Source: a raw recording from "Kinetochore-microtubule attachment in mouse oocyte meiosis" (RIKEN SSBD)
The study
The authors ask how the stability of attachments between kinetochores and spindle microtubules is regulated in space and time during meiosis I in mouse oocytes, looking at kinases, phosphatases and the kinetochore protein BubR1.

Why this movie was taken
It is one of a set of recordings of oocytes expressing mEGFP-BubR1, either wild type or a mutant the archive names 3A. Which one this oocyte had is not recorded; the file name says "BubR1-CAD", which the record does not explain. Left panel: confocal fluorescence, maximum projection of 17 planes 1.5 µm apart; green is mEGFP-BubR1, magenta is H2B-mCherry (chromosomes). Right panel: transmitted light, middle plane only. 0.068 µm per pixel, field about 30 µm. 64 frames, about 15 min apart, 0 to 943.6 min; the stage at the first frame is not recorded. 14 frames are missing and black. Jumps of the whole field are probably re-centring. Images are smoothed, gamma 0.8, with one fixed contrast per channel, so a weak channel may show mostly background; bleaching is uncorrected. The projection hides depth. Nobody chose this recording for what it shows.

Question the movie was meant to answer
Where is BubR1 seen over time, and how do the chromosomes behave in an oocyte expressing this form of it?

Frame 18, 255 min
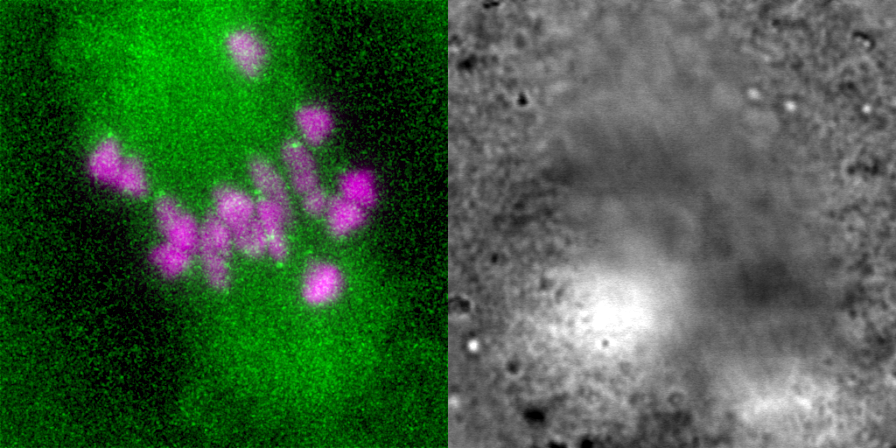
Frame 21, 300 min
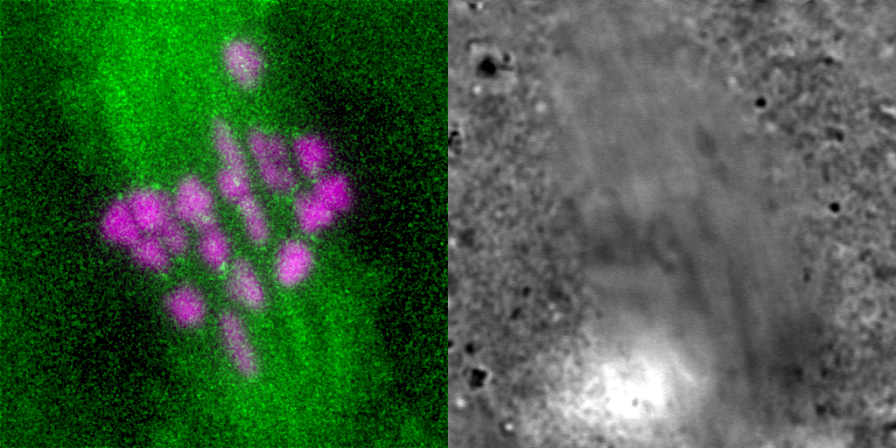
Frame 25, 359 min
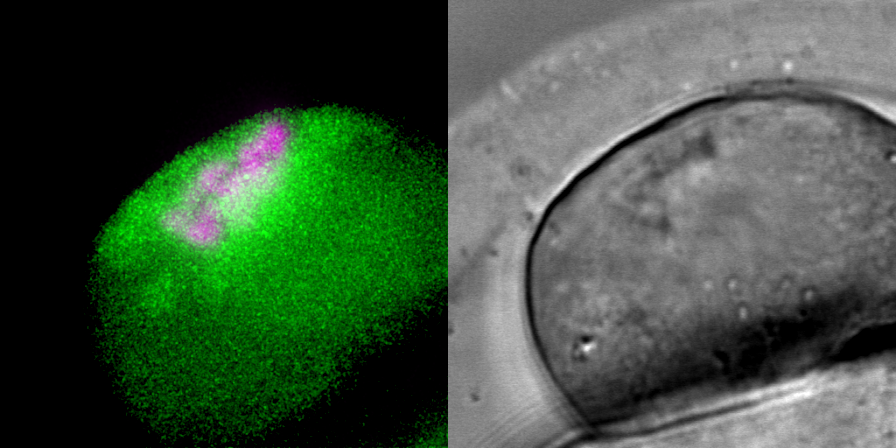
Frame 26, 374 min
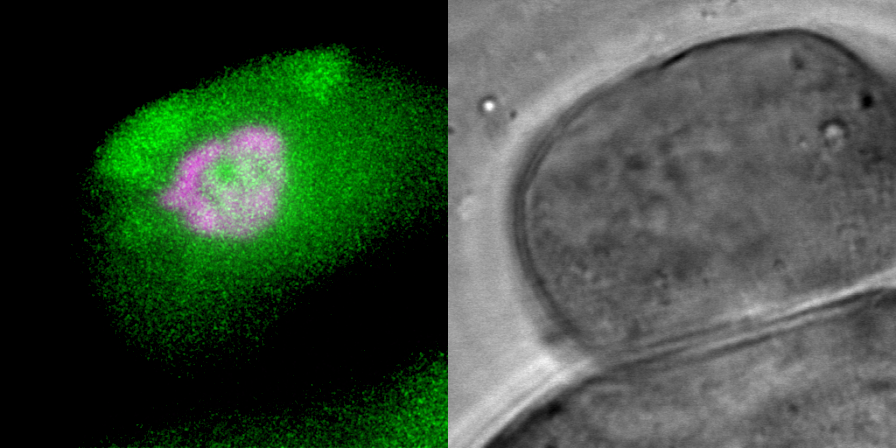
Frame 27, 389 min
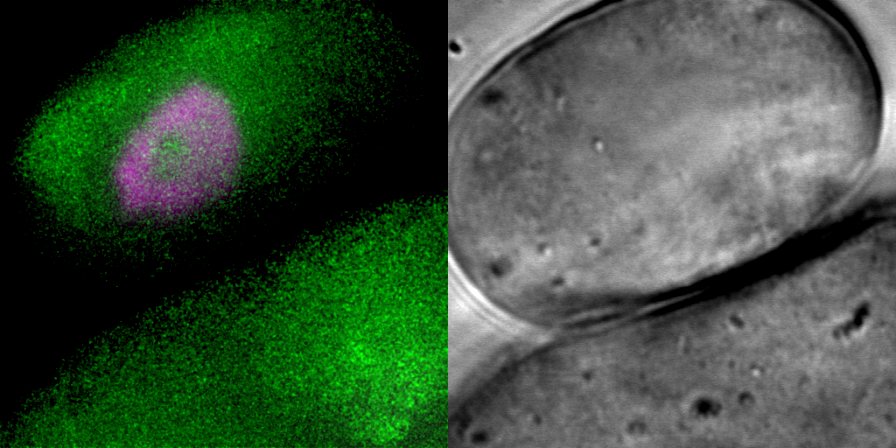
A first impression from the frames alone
Anaphase I begins early and without a compact metaphase plate. Seen: the bivalents are still staggered along the axis at 300 min. By 330 min (notes) smaller bodies are strung along about 24 µm, and by 359 min one set lies in a separate lobe. Onset is therefore about 4.5-5.5 h after nuclear envelope breakdown. Known: mouse oocytes can tolerate a few misaligned bivalents, but the checkpoint normally delays anaphase while attachments are immature. Inference: this BubR1 form or its expression level weakened the checkpoint, or attachments became stable, possibly incorrectly, before alignment. Early anaphase may also just be variation between oocytes.

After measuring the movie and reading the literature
Egg divides early with its chromosomes still scattered
One mouse egg cell began its first chromosome division about five hours after its nucleus broke down, and in the last image before that several chromosome pairs still sat well away from the middle of the spindle, which is early and untidy but of a kind already known for mouse eggs.

The cause cannot be tested here: the BubR1 form of each oocyte is unrecorded, there is no uninjected control, and no checkpoint or attachment reporter. What follows is what was seen in one oocyte, set beside three others.

In the first meiotic division twenty bivalents normally gather near the spindle equator before homologs part. Here the nucleolus is intact at 0 min and gone by 30 min; homologs are joined at 300 min and separating at 330 min. Anaphase I therefore began 4.5-5.5 h after nuclear breakdown, as the reader said. At 300 min the chromosomes spanned 16-17 um along the spindle, and 6-7 of 20 objects lay more than 4 um from the middle. Their mean distance to the equator had hardly changed since 210 min, although the range and SD shrank slowly. The same measure recovers a tight plate in L11.

The images could mislead in two ways. They are maximum projections in which bivalents overlap, and the 315-min frame is missing. L3 tightened within 30 min, so an unseen plate is possible; here it would also have had to come apart over 23 um in the same interval. I think this unlikely, not excluded.

The full combination appears in 1 of 4 movies. L3 has overlapping timing, about 5.0-6.2 h; L19 an equally loose last sampled arrangement but at least 6 h; L11 made a compact plate and showed no visible polar body for about 15 h. Spread intervals overlap between this oocyte, L3 and L19, so it is not shown to be unusually scattered within the set. Kinetochore BubR1 contrast declined before anaphase, noisily, but stayed high on L11's compact plate, so it is no measure of alignment.

The best reading is a fast oocyte dividing by attachment and timer rather than by alignment, which reviews describe for this cell. Published controls, from other cohorts, are later: securin falls from about 6 h, polar bodies appear at about 8 h. Some checkpoint weakening by the added BubR1 is possible but undemonstrated. The nearest paper opened, PMC5733479, already describes accelerated meiosis I after BubR1 loss and anaphase before congression without Mps1. The source abstract describes a timer independent of bivalent stretching; the paper and Figure 6 could not be read. The observation stands, its proposed causes remain open, and nothing new in principle is left.

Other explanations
1. BubR1 form or dose weakened the checkpoint (about 18%). For: early onset; BubR1 loss accelerates meiosis I. Against: form, dose and endogenous BubR1 unknown; L11 in the same set showed no visible division for about 15 h; untested.
2. A plate formed unseen at 315 min, or the projection exaggerates the spread (about 14%). For: 315 min is missing; L3 tightened within 30 min. Against: here plate formation and homolog separation over about 23 um would both have to fit in 30 min; the 300-min spread holds over +/-20 degrees; the distal bivalent is visible in frames 18-21.
3. The BubR1 form changed attachment stability before alignment (about 10%). For: a phosphomimetic alters timing of microtubule stabilisation. Against: '3A' is presumably non-phosphorylatable (inference), expected to delay it; untested.
4. Sick or photodamaged oocyte (about 3%). For: large vacuole-like bodies later. Against: a separate lobe formed and later chromosomes re-formed a plate-like array.

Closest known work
Nearest opened: PMC5733479, review. Oocyte checkpoint 'rather leaky'; BubR1 loss accelerates meiosis I; without functional Mps1 anaphase I precedes congression. Same: early anaphase with unaligned chromosomes. Differs: loss of function; here BubR1 is added, form unknown. What is left as new: one unlabelled oocyte, no new principle.
PMC7072534 (opened): review of Yoshida 2015 and Lane 2012; timer and early attachment. Same concept.
PMC4614028 (opened): Zwint-1 knockdown, polar body about 1 h earlier (6 h 58 min against 8 h 5 min) with misalignment. Different gene.
PMC12214816 (opened): Mps1 inhibition or MAD2 removal accelerates anaphase; Mps1 inhibition misaligns chromosomes.
PMC4319955 (opened): control spread and securin timing; comparator.
PMC3898714 (opened): meiosis I unaffected by rare misaligned bivalents.
PMC3220673 (opened): a single bivalent keeps the checkpoint active; counterpoint.
Lane 2012 and Gui and Homer 2012 are probably closest but known only through citations; PMC3347686 is not in the open collection.

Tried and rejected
Fixed-threshold green-spot counts gave hundreds of noise peaks; replaced by peak contrast against local background. Early-prometaphase axes were unstable because bivalents look round. Between-movie BubR1 brightness was rejected because contrast differs per movie. My earlier statement that congression had stalled was too strong: SD and range fell slowly. The claim that this oocyte is more scattered than the others was dropped: intervals overlap. L11 loosening its plate at 464 min with kinetochore BubR1 falling 64 to 42 and no visible polar body may be failed anaphase or arrest; unresolved.

